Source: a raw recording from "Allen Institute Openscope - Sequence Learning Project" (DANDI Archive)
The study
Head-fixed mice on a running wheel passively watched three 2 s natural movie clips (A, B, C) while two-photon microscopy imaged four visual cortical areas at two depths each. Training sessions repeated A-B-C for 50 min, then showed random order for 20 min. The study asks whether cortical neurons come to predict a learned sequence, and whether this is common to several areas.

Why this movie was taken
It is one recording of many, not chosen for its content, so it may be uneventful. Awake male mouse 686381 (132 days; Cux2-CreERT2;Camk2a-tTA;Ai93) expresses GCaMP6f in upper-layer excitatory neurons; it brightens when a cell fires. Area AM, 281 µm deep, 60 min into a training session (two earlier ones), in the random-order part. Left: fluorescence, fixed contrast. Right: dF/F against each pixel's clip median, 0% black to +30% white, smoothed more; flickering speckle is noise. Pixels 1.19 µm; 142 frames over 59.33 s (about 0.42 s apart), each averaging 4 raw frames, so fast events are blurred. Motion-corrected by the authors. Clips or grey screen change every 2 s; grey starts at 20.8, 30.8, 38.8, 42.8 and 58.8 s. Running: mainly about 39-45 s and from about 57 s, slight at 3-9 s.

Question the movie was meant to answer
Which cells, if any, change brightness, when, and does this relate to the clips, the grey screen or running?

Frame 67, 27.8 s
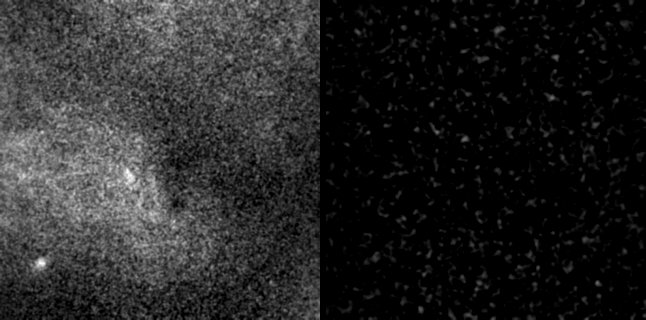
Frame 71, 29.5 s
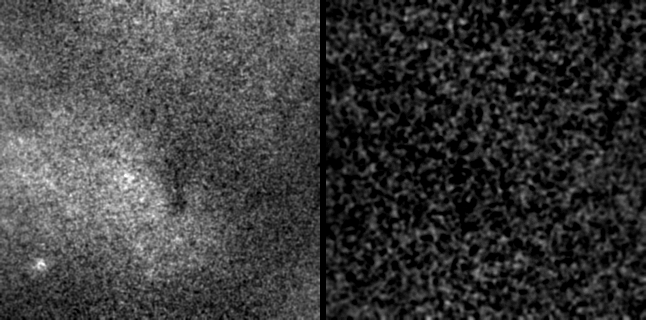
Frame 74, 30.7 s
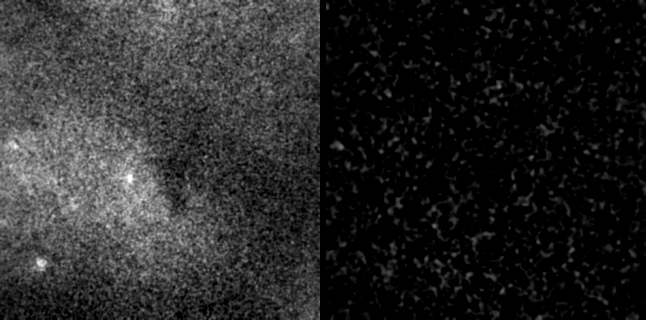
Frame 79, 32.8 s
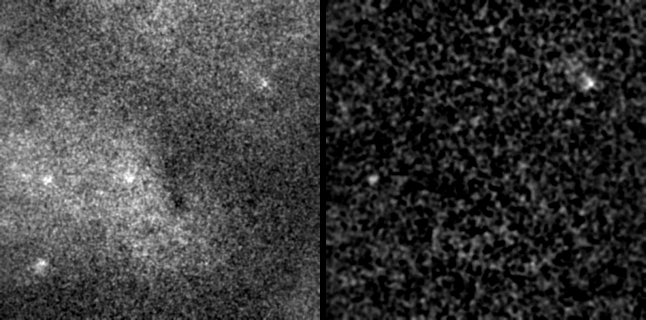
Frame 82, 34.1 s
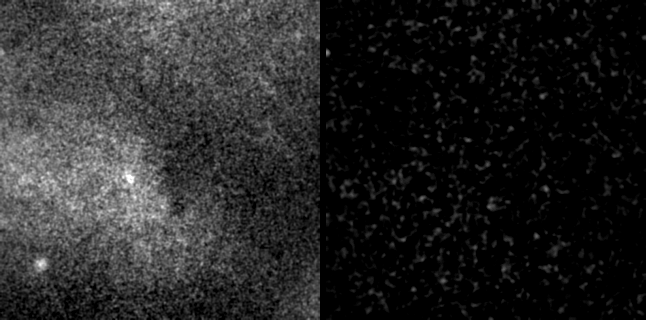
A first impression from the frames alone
One neuron brightens in every grey period that begins in the movie. Seen: rises at 21.0, 31.6-32.4, 39.1-39.6, 43.3 and 59.3 s. The two strongest grey events (43.3 and 59.3 s) have the same delay, about 0.5 s after grey onset. Two of the five greys occur at rest. It also fires strongly at 53.4 s, in the second C of a C-C repeat. Inference: the cell may signal loss of contrast, a luminance step, or an unpredicted transition. The early grey events are weak, the cell was found by searching one minute, and three greys overlap running, so the preference is moderate and the surprise reading is low in confidence.

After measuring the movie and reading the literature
One visual neuron fires when clips turn grey
One neuron in a mouse's anteromedial visual cortex brightens when a movie clip gives way to a blank grey screen, in all five greys that begin in this minute, and a matching cell at the same spot does so five days later with the mouse still; in both minutes the only other strong response is to the one immediate repeat of clip C.

What could not be tested comes first: the clip frames and pre-training sessions were unavailable, so the cause is inferred. A whole-screen brightness step, the one cause I could test, came out against.

Most neurons in this dim AM field are nearly silent, but one small cell brightens when a movie clip gives way to grey: 5 of 5 greys that start in the movie, one weakly (z 2.6) and one cut off by the file end [9]. Grey epochs rank 1, 2, 4, 5 and 6 of 30 (p=0.0001; 0.0003 without the truncated grey [10]), and this is the only one of 17 active cells to survive correction for searching (p=0.001 [12]). The image does not move (0.1 px or less [9]). Screen light leaks in evenly and cannot draw a cell [25]. Averaging four raw frames blurs timing, so the claimed shared 0.5 s delay is not established.

The key test was rec_16015080, the same field five days later with the mouse still. Mean images, without activity, predicted the cell's position [12, 13], and the top grey-preferring cell of 43 lies there. For that one position p is 0.002-0.006 [13], with 0 of 800 random positions matching [33]; as a blind search it would only reach 0.061 [12]. Over both days 9 of 9 clip-to-grey changes give z 2.2-7.6, and 0 of 2 grey-after-grey exceed 1.8 [14]. Running is not the full cause.

Two further patterns are suggestive only. The single C-C repeat in each movie is the strongest non-grey epoch by peak in all 12 analysis variants [34], while C followed by A or B, and C preceded by A or B, give 0 of 22 above 1.7 [14]. Greys after C or A exceed those after B in 20 of 20 pairs by peak, but only 16-19 of 20 by mean, and this was seen after the fact [34].

So it is probably not purely a cell for absence of contrast, nor a general surprise cell, since C-B, A-C and A-A are untrained yet silent. Against this, one B-B trial reaches 2.5 (3.6 unsubtracted), and one grey response peaks late and outlasts the grey [13, 14]. The brightness step at C-A is large but silent 5 of 5 times [14, 25]. I infer a local receptive-field response to particular image changes (about 60%).

No source paper was found [3, 15, 30]. Grey-active neurons in mouse visual cortex are known (PMC12094227 [27], PMC10849505 [23, 32]). What remains new is small: one matched cell, two minutes, five days apart, with two C-C trials.

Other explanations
RUNNING as full cause (about 3%): 3 of 5 main greys overlap it, but 2 do not and the replicate mouse never ran [9, 13]. It may raise gain (largest main peaks at 43.3 and 59.3 s).
GENERAL SURPRISE after A-B-C training (about 7%): C>B 0 of 5, A>C 0 of 4, A>A 0 of 2 and B>B 0 of 6 above z 3, though untrained transitions. Against this reading's rejection: one B>B (54.9 s, replicate) reaches 2.5, and 3.6 without neuropil subtraction [14]. Required test, pre-training sessions of this field, could not be run, so a selective learned signal is not excluded.
TONIC GREY / absence-of-contrast cell (about 15%): against it, 0 of 2 grey-after-grey responses and 2 of 2 C-C; for it, one grey response peaks late, at 6.73 s, and spills to z 3.5 after grey ends [13]. Adaptation could explain weak second greys.
TRANSITION- or history-selective cell beyond a local step (about 15%): fits the table; not separable here.
CHANCE (under 1%): significant after search, then repeated at a fixed position.
ARTEFACT (under 1%): motion, saturation, light leak checked [9, 25]; 4-frame averaging and dF/F projection blur time but cannot place a spot at one location in 9 of 9 greys. Bleed-through from the paired imaging plane and registration to a different overlapping cell were not testable.

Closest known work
PMC12094227 (opened by search words), nearest: in Allen change-detection recordings two neuron clusters (STIM-OFF) are suppressed by images and raised in the interstimulus interval and omissions; read as rebound and expectation. Same: firing in grey periods. Differs: spikes, brief images, task; no tracking of a cell over days or dependence on clip pairs in passages read. Left as new: one AM cell matched over five days, plus the suggestive C-C exception.
PMC10849505 (opened in part): L2/3 V1 sequence learning; gray-responsive cells, a group active about 300 ms after gray onset, no substitution errors. Differs: gratings, V1, cells not tracked across days.
PMC12803279 (opened in part): global/local oddball in V1, with offset responses; differs in stimuli and area.
PMC12893793 (opened in part): V1 neurons change heterogeneously with mean luminance; no clip-to-grey test in passages read.
PMC7237886 (opened in part): gray periods only as method in passages read.
PMC8397750 (abstract only): within-movie V1 responses over weeks.

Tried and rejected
A check failed (missing module). 42.08 s event: attributed to a neighbour about 7 px away [10]; it still gives the ROI z 3.3. Global luminance step as sufficient cause: rejected [25]. General repeat detection: B>B 0 of 6 and A>A 0 of 2 above z 3, but one B>B is 3.6 without neuropil subtraction [14]. Population C-C plus grey cells: 1 of 17 (this cell), 1 of 43 (this cell again), 0 of 48 in LM [19], so nothing general is claimed. With a 6 px ROI unsubtracted, C-C falls to rank 2 of the non-grey epochs by mean in both movies [34]. Grey cells in rec_16015422 and rec_16015644 also fire in grey-after-grey, so look more sustained [14]. rec_16015566 not opened: no grey. My first draft said the result was unchanged without neuropil subtraction and that clip-end light fitted the C/A versus B order; both were too strong and are corrected.

